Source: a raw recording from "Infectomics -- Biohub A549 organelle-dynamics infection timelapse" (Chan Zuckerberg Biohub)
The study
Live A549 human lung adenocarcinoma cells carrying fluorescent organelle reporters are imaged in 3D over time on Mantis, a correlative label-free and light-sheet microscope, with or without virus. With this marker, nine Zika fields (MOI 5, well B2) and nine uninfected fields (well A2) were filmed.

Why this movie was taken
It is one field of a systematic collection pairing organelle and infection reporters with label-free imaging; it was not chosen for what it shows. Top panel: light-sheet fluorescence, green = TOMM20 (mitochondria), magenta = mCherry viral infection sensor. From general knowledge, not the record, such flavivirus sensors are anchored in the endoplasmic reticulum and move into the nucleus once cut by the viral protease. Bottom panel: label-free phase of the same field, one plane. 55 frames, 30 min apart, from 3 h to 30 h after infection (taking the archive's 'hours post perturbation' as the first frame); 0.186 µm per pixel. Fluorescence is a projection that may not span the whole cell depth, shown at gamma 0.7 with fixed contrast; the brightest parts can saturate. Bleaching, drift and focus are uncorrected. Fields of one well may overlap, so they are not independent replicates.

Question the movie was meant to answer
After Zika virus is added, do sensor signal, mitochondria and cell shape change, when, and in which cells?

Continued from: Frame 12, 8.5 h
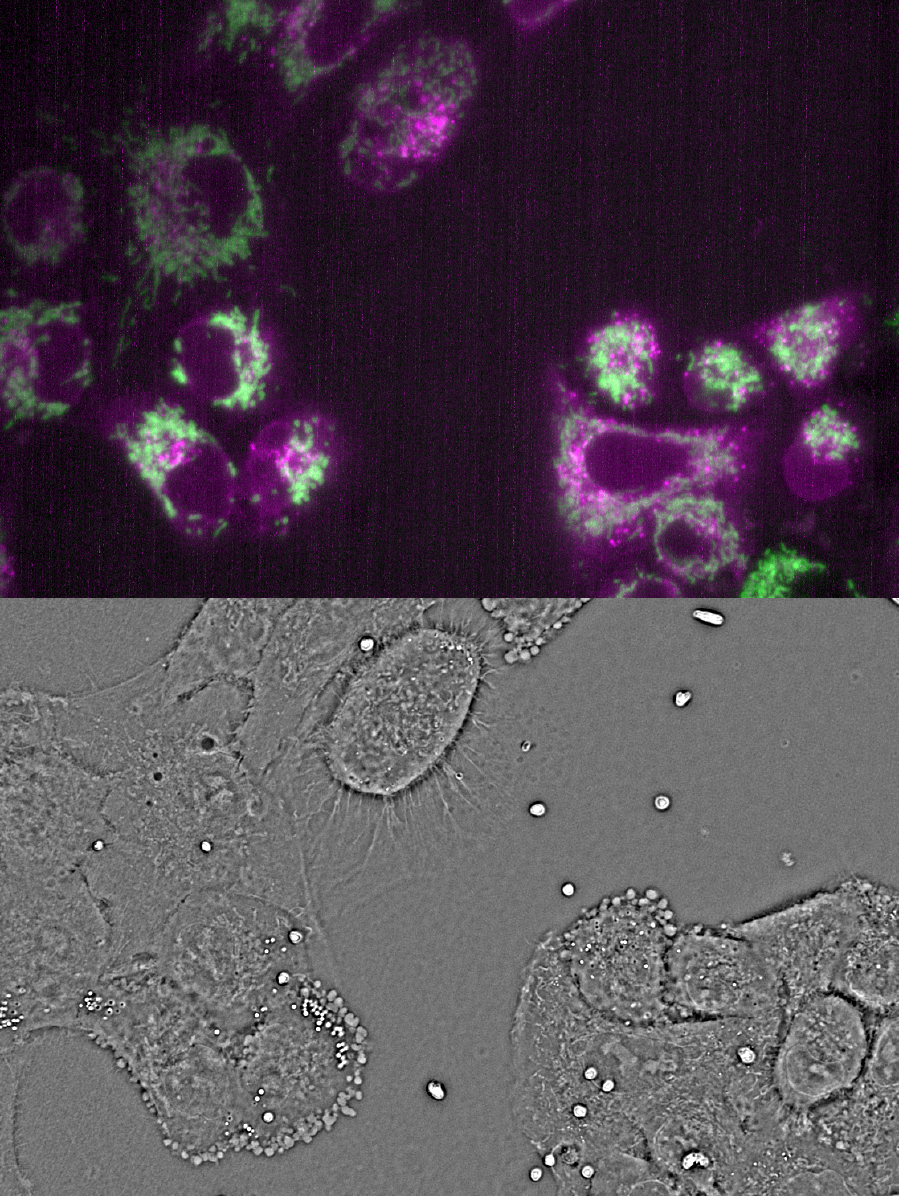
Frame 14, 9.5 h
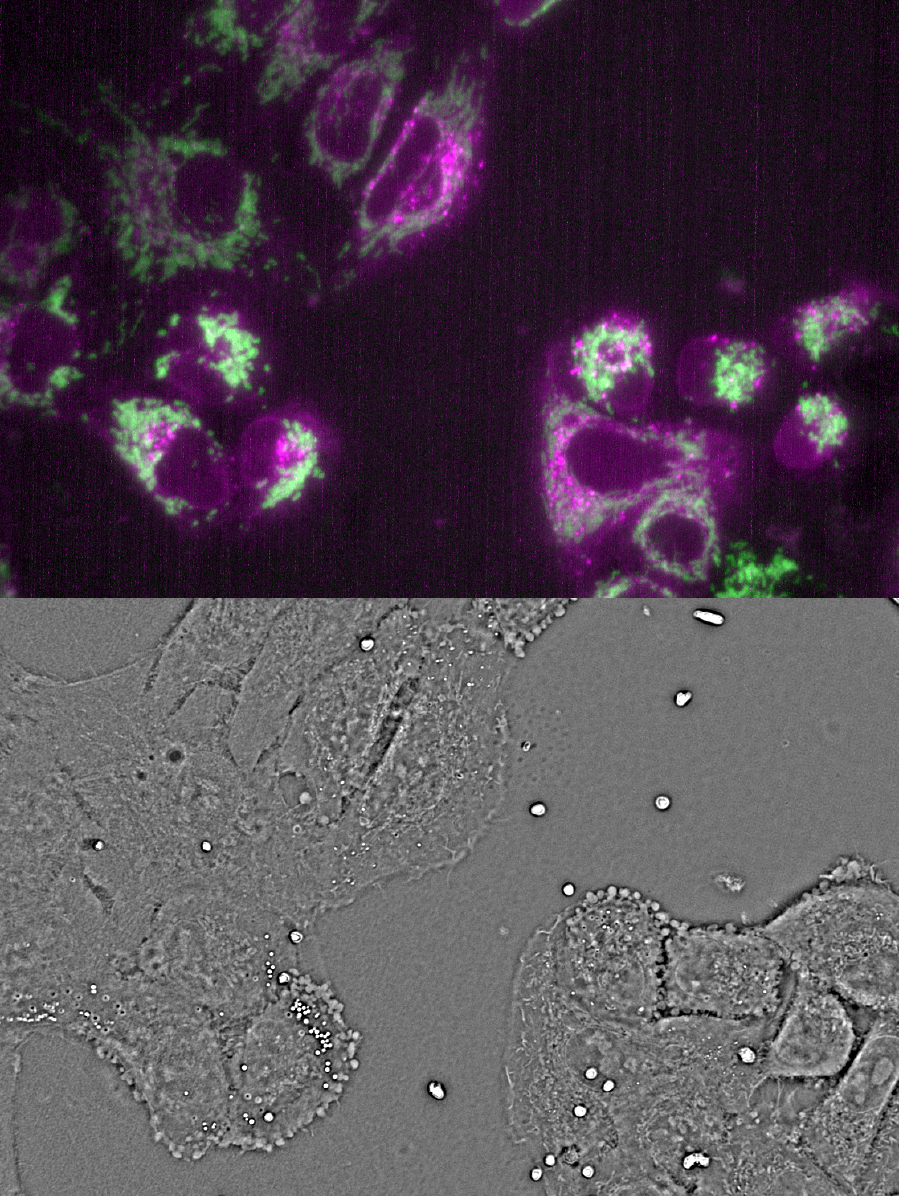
The large edge cell of the larger island has completed mitosis: by 9.0 h it has become two narrow, spiky daughters, and by 9.5 h they lie flat around elongated nuclei, with a broad lamella at the free edge. Only two daughters are visible, so the abnormal division suggested earlier finds no support, though unequal chromosome sharing cannot be seen. The outer daughter briefly sends a process tipped with a small lamella along the island edge, probably helping it re-adhere. It also inherits most of the mCherry puncta, which were already clustered to one side before cleavage, so sensor differences between sisters can arise without infection.

In the small island, the newest daughters' nuclei emerge as hazy discs while their mitochondria stay compact at one pole, repeating the earlier post-division pattern. Cell borders there are straighter, with clearer gaps, possibly from contractility. Blebs persist on the older pair, while their mitochondria tighten to one side. No nucleus clearly fills with mCherry, so protease activity remains unproven.

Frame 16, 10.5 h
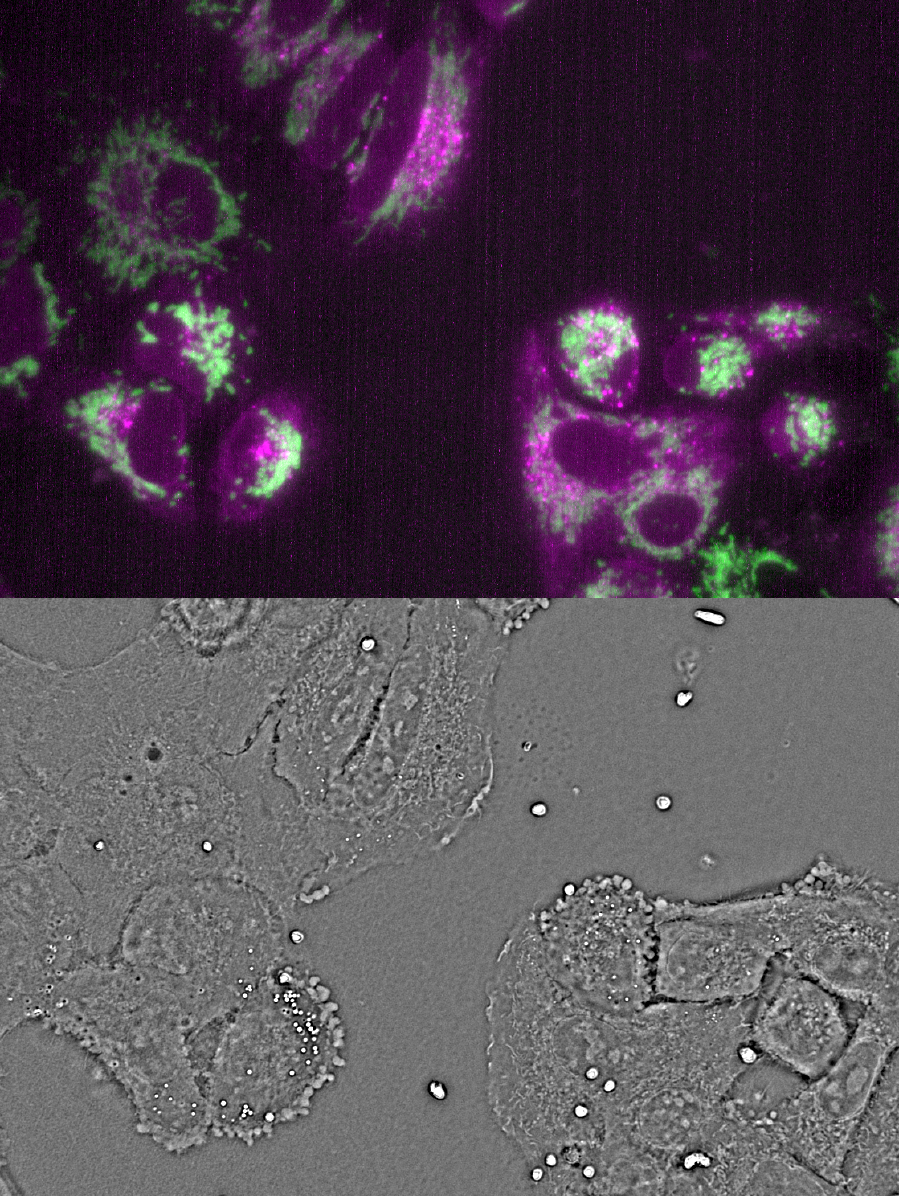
The larger island's newest daughters are moving from post-mitotic spreading into polarised interphase cells. At 9.5 h mitochondria still ringed both nuclei. By 10.0 h the outer daughter's TOMM20 network and mCherry puncta had gathered on the flank facing the free edge, and by 10.5 h its sister's network also lies mostly away from their shared border. Probably the microtubule centre and dynein-driven transport set this side, so it need not be viral.

Below, the two blebbing daughters pull apart, opening a cleft between bodies that abutted at 9.5 h, with the nucleus of one narrowing alongside it. Cortical contractility weakening their contact is plausible, and the persistent blebs fit that, but do not show infection.

In the small island, the lower daughter of the first division contracts and blebs at 10.0 h, then is smooth and angular again by 10.5 h, so its cortex can tighten and relax within an hour without dividing. Mitochondria of the blebbing upper daughter largely cover its hazy nucleus, so its sensor level there cannot be judged. A contracted, rough-edged cell appears at the field's upper border, possibly entering mitosis. No unobscured nucleus clearly fills with mCherry.

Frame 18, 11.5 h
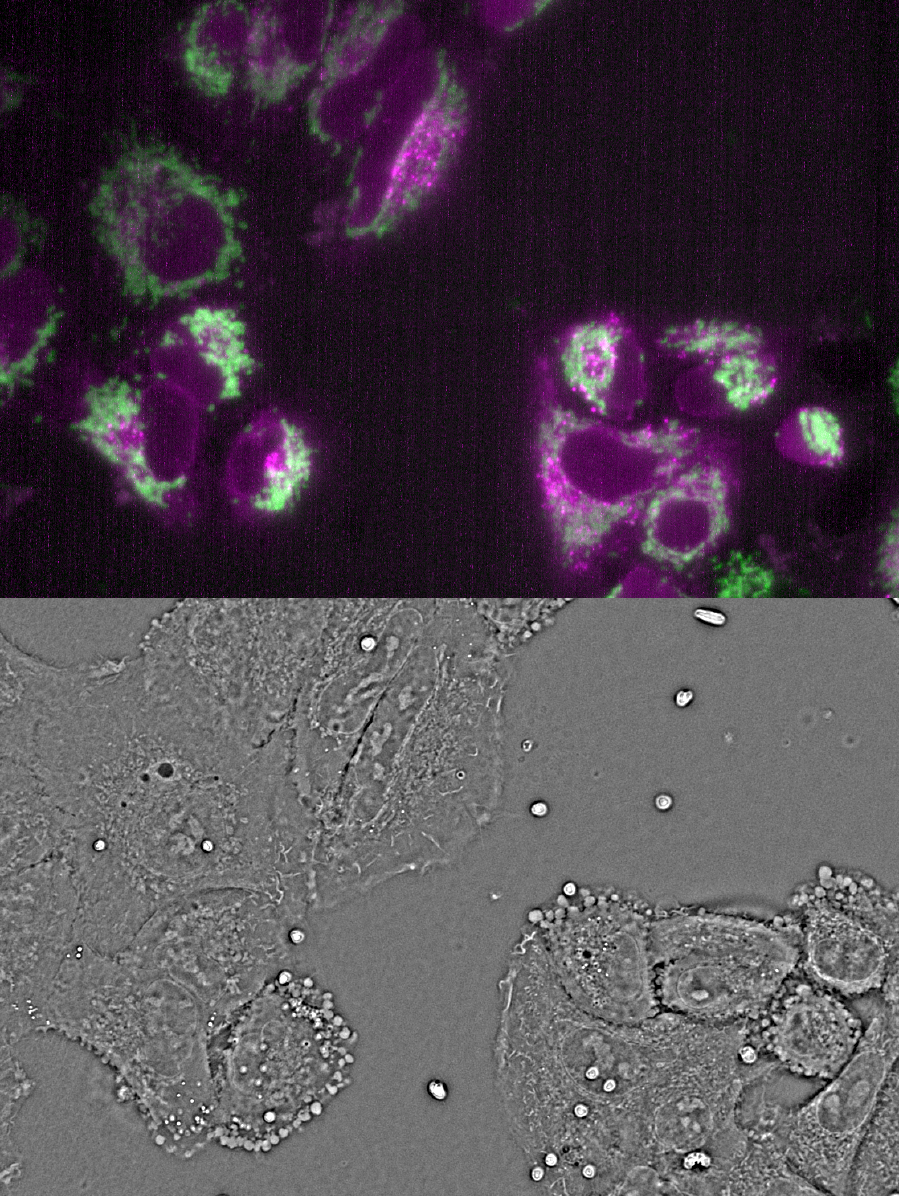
Several small-island cells are tightening while in interphase, so mitosis no longer explains all the rounding. The lower daughter of the first division, smooth and angular at 10.5-11.0 h after its brief contraction at 10.0 h, is again smaller, rounder and studded with blebs at 11.5 h. Contraction is therefore coming in pulses. Its mitochondria condense beside an intact nucleus rather than mixing through the cell, which argues against mitotic entry. A neighbour at the free edge blebs more too. Cortical actomyosin contraction is likely; viral, post-mitotic or other stress could be the trigger.

In the upper blebbing daughter, TOMM20 marks a ring of mitochondria around mCherry puncta, probably lysosomes or aggregates gathered near the centrosome. By 11.5 h this mass has shifted aside, exposing the nucleus as a moderate haze.

Nuclei of some cells now look slightly fuller with mCherry, most clearly the smaller lower flat cell and the contracting daughter, whose greater thickness may add to its signal. That could be the first low protease activity, but the levels still overlap those of nuclei in uninfected fields. The contracted upper-border cell respreads by 11.0 h, consistent with division, though its sister is not certain.

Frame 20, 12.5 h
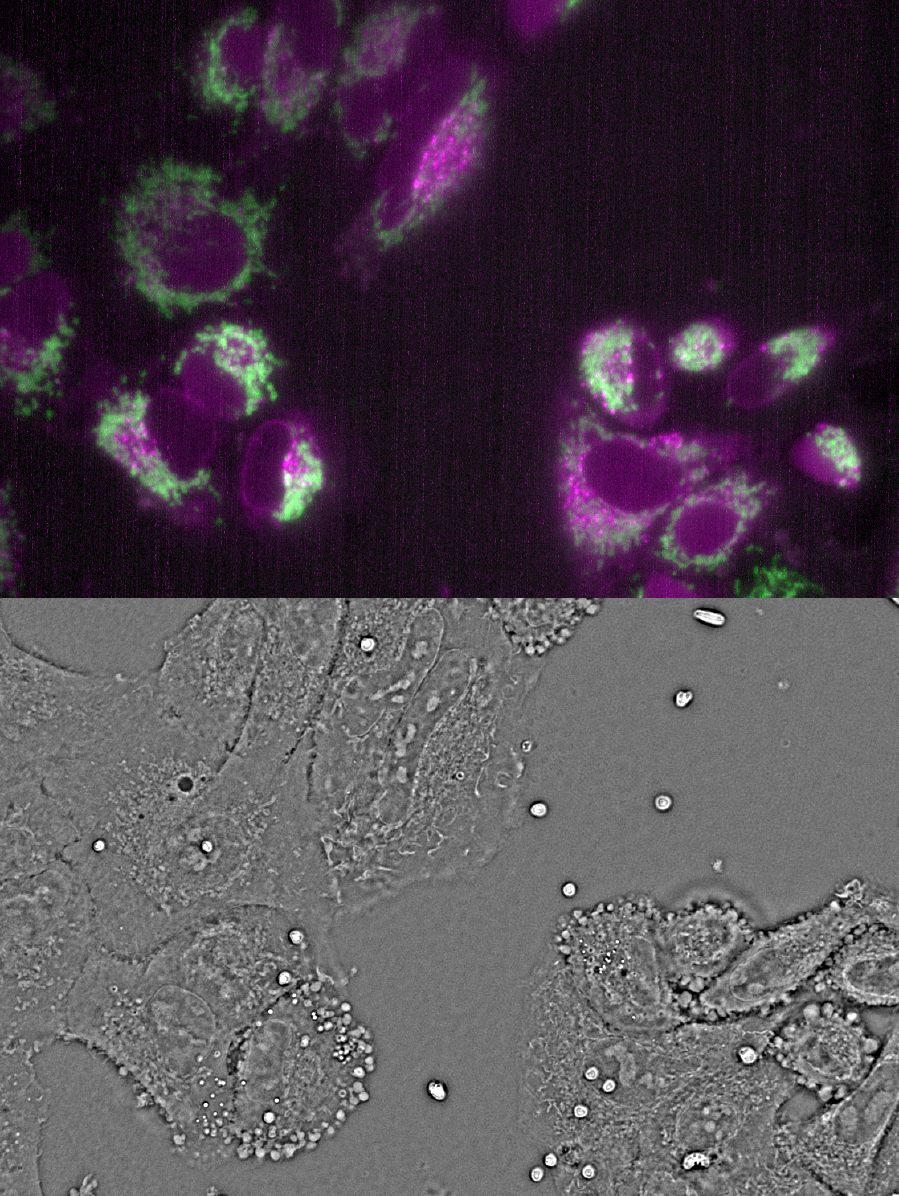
Contraction is spreading through the small island. Along its upper edge, two TOMM20-marked networks lay stacked at 11.5 h, one above a cell with a visible nucleus. By 12.0 h the upper network has condensed into a small, round, blebbing cell, while the cell beneath elongates into a spindle with its mitochondria at one end. The lower cell keeps a hazy nucleus throughout, so retraction of two overlapping neighbours fits better than a new division. The round cell is probably the upper daughter of the first division, which had moved to the free edge. The large flat cell below keeps a spread network, so the response differs between neighbours. The lower daughter relaxes at 12.0 h and blebs again at 12.5 h.

In the larger island, the blebbing edge daughter presses back against its sister, narrowing their cleft. Its perinuclear mCherry clump loosens, and by 12.5 h a thin mCherry rim outlines a dimmer nuclear interior. Similar rims occur in uninfected fields, so this fits ER-anchored, uncleaved reporter in the nuclear envelope: strong contraction here comes without clear protease readout.

Elsewhere nuclear mCherry is now rising in several cells together. In one hour it climbs by about a third in the small island's smaller flat cell and by a seventh in the larger one, and a daughter in the larger island brightens too. This is probably the onset of NS2B-NS3 activity; in A549 cells with a similar reporter, nuclear entry was first seen at 8-9.5 h (PMC5850402).

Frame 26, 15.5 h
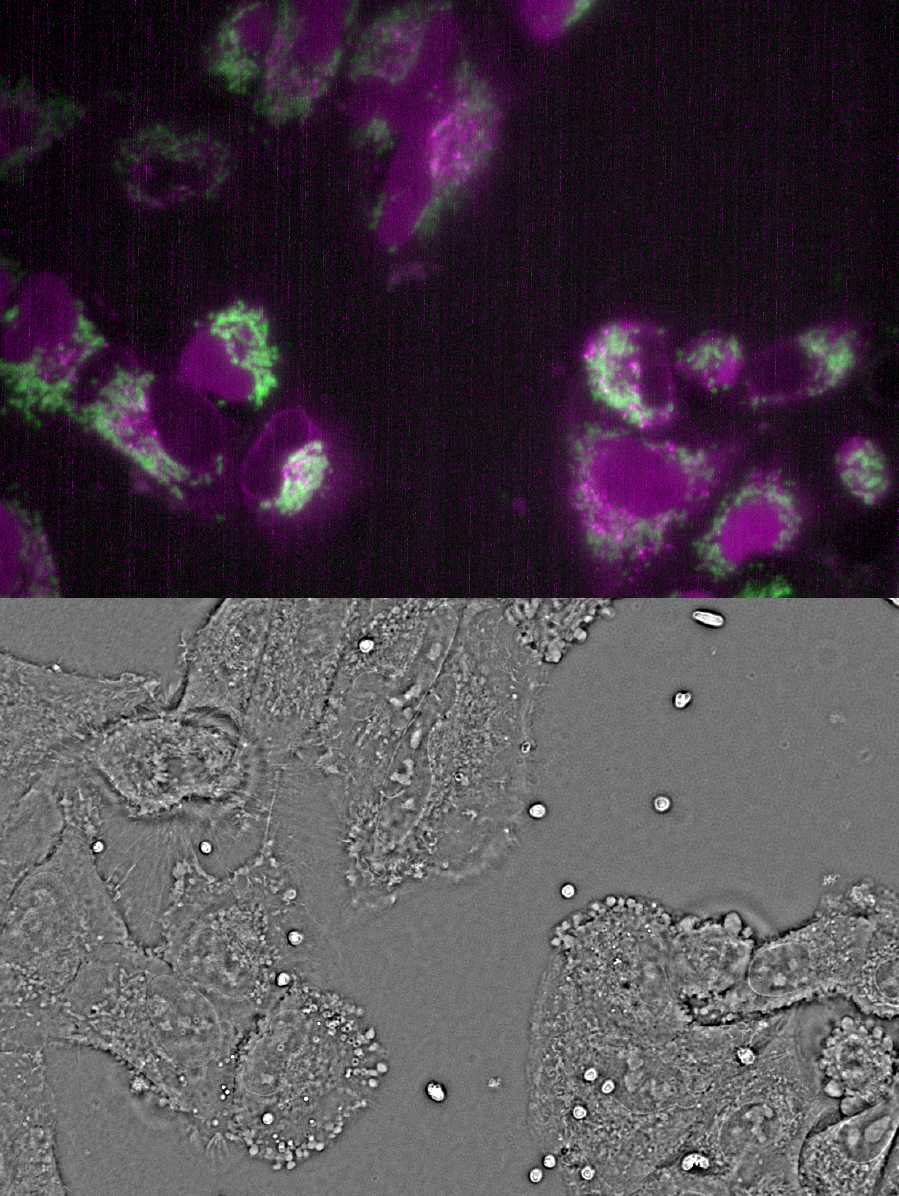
The small island now gives convincing signs of viral protease activity, in flat and contracted cells alike. In its two flat cells the nuclear mCherry rise under way since about 12 h continues: by 15.5 h it reaches about 1.8 times the 12.5 h level in the smaller cell and 1.5 times in its larger neighbour, and both nuclei are evenly filled. Cytoplasmic puncta in the larger cell fade meanwhile. This fits NS2B-NS3 freeing mCherry from the ER, and nuclei in uninfected fields show no such rise. Both cells keep spread shapes and TOMM20-marked mitochondria around the nucleus, so here the readout precedes obvious collapse.

The contracted, blebbing cells differ. Two keep dim nuclei, one with a faint mCherry rim, but the smallest shows mCherry filling one side from 13.0 h, resolving by 14.5-15.5 h into a smooth nuclear disc beside its mitochondria. Blebbing therefore neither marks nor excludes protease activity. In the larger island, the upper daughter's nucleus beside its mitochondrial crescent also fills, while its blebbing neighbour's stays rimmed.

The large island's central flat cell retracts from 15.0 h and rounds by 15.5 h on retraction fibres, probably entering mitosis. Its TOMM20 dims, perhaps because the rounded cell leaves the imaged depth.

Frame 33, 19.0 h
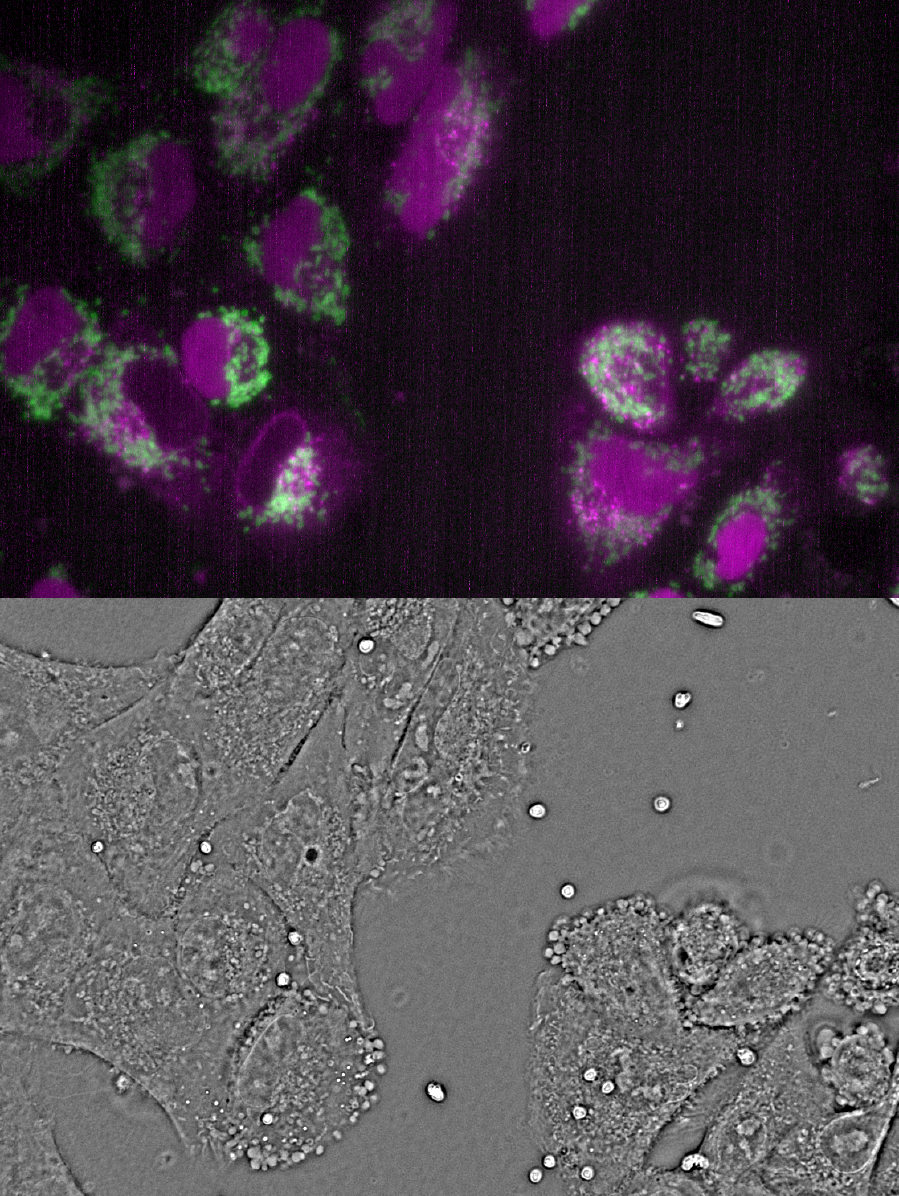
The large island's rounded cell completed mitosis between 15.5 and 16.0 h, so A549 cells still divide 16 h after virus exposure. Its flat daughters fill the former gap, and TOMM20 signal returns, supporting the idea that it dimmed because the rounded cell left the imaged depth. Their nuclei regain even mCherry by 16.5 h at about the level the parent's nucleus had before rounding, as expected when soluble mCherry is re-imported. The sisters then part: by 19.0 h one has brightened by nearly half while the other stays level, so cleavage may be advancing in one of them. The brightening daughter also carries the parent's dark vacuole, now lying in or over its nucleus.

Elsewhere, nuclear mCherry strengthens in flat cells. Beside one bright nucleus, mitochondria shift from a tubular crescent toward separate granules, suggesting fragmentation.

The small island's contracted cells worsen: by 18.5-19.0 h the spindle-shaped one has become a compact, blebbing oval, with mitochondria now hiding its nucleus. The smallest keeps its mCherry disc to 16.5 h, then rounds up further; from 17.5 h only mitochondria are seen, so its nucleus has probably left the imaged depth. The large island's blebbing cell keeps its mCherry-rimmed, dim nucleus, so severe contraction and sensor readout remain poorly coupled.

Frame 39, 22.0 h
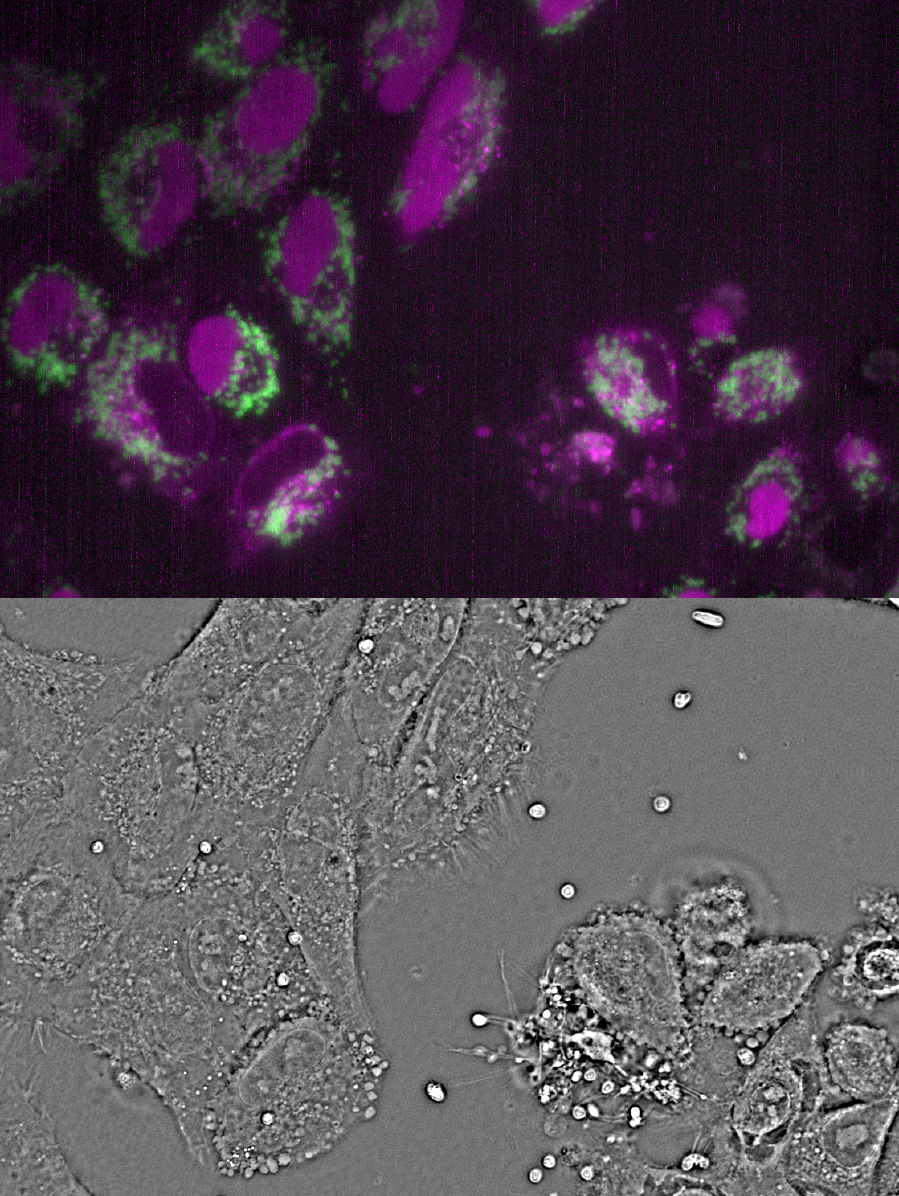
The small island loses its first cell to what looks like apoptosis, and it is the large, flat, sensor-positive one. It stays spread through 19.5 h, draws in by 20.0 h, and by 20.5 h has broken into clustered blebs. By 22.0 h a shrunken remnant and mCherry-bearing fragments remain among thin retraction fibres. Its TOMM20 signal vanishes at 20.0 h but is back in the collapsed mass at 20.5 h, so the mitochondria briefly left the imaged depth as the cell contracted; the marker was not lost. Death comes about 8 h after its nuclear mCherry began to rise. In A549 cells with a similar reporter, more than half died within 16 h of nuclear entry (PMC5850402), so viral killing is likely, though one cell cannot prove cause.

Its smaller sensor-positive neighbour stays attached with mitochondria around a bright nucleus, so protease readout does not set a fixed time of death. Nearby blebbing cells outlive it: one exposes a dim, mCherry-rimmed nucleus, while in the smallest the mCherry mass last seen at 16.5-17.0 h returns from 20.5 h and strengthens as TOMM20 shrinks. Its already filled nucleus coming back into view explains this better than new cleavage or nuclear condensation.

The larger island keeps its filled nuclei and spread cells; its blebbing cell persists, so blebbing there was not terminal.

